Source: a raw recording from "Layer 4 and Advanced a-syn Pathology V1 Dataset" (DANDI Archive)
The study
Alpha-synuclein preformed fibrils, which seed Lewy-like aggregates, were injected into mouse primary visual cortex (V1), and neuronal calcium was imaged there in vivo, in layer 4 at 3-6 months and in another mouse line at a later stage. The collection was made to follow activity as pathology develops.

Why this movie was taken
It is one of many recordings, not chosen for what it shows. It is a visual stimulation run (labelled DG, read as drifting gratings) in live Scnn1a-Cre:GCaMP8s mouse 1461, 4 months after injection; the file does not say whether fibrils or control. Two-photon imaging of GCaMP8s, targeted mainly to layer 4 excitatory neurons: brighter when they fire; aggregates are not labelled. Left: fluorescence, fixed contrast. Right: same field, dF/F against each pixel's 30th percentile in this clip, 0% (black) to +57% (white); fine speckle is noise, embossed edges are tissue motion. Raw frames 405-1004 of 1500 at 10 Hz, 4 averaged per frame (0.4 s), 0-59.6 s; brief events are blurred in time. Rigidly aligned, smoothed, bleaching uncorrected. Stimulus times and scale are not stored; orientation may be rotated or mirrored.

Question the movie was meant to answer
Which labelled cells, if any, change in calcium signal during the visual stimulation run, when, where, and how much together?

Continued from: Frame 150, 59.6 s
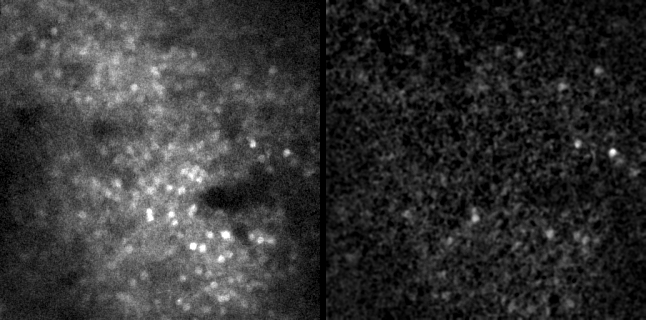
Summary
Layer 4 excitatory neurons receive thalamic input, amplify it through local recurrent connections and pass it on. Spiking admits calcium, which brightens GCaMP8s. Here the neurons fired sparsely and in turn, in scattered cells rather than as one population. Individual neurons led early (0-14.8 s), with some local overlap near 11-14 s. Small groups rose beside the gap and in the upper cluster at 16.8-18.4 s. Brain movement near 20.4 s obscured activity; strong single-cell signals followed at 22-32 s. Two distant neurons overlapped at 22-28 s and 36-40 s but diverged between and after. Scattered volleys came at 34.0 and 52.4 s, and activity stayed mainly around and beyond the gap until 59.6 s. Many signals lasted seconds, so repeated spiking probably sustained them. A weak field-wide signal rose and fell about every 4 s, from 18% below its usual level (25.6 s) to 15% above it (55.2 s), most likely shared neuropil input.

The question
Partly answered. Scattered neurons clearly changed: an outer upper-cluster cell (18.0, 21.6-24, 36-40 s), a near-margin cell (22.8-32, 36-40 s), a soma beside the gap (22.8-25 s), a margin cell (14.4-17.6 s), a cell far below the gap (8.4, 32.4, 36, 40.4, 44, 52.4 s) and a pair beyond the gap (11.2, 50-59.6 s). Several reached the +57% ceiling, so their peaks are unknown. Among cells, coordination was limited; the clearest case was the outer-cluster and near-margin cells, whose signals correlated at 0.67 over the clip despite periods apart. Across the field, the shared signal kept a steady 4 s phase for the whole minute, swinging about 10% on average. A spontaneous run from the same mouse shows equally large swings but no 4 s phase; its other grating run shows it weakly and a grating run from mouse 1389 strongly. That makes a stimulus-locked neuropil response likely, as reported for gratings in layer 2/3 (PMC5519560), but stimulus times are needed to confirm it. Most single cells did not follow the cycle, and tuning cannot be judged. Without group identity nothing can be said about pathology.

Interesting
1. The pair beyond the gap overlaps, then diverges, with either neuron leading (11.2, 50.0-52.4, 55.2-56.8, 57.6-59.6 s). They may share some input but differ in tuning or threshold. Moderately sure of the pattern, unsure of the cause. Test: repeated timed gratings, measuring tuning and trial-to-trial correlations after neuropil subtraction.

2. Some neurons stay bright for seconds through falls of the shared signal (the inner neuron of the pair, 52.0-56.0 s, with a dip). This could be sustained visual drive, spontaneous firing or abnormal excitability. Fairly sure that spiking is prolonged; no evidence favours pathology. Test: compare grating, grey-screen and dark periods in fibril and control mice, with targeted recordings.

3. The shared signal can fall by 17% within 0.4 s (52.8 s) while somata stay sharp and in place, so neuropil calcium is favoured over focus. Blood-flow changes can also alter two-photon brightness (PMC12119086), so they are not excluded. Two neighbouring upper-cluster somata also take turns (the corner cell at 0-10 and 49-56 s, its neighbour at 18-25 and 36-45 s); nothing around them changes, so different firing is likelier than a moving plane. Test: align to stimulus times, and add a calcium-insensitive red marker with pupil and running records.

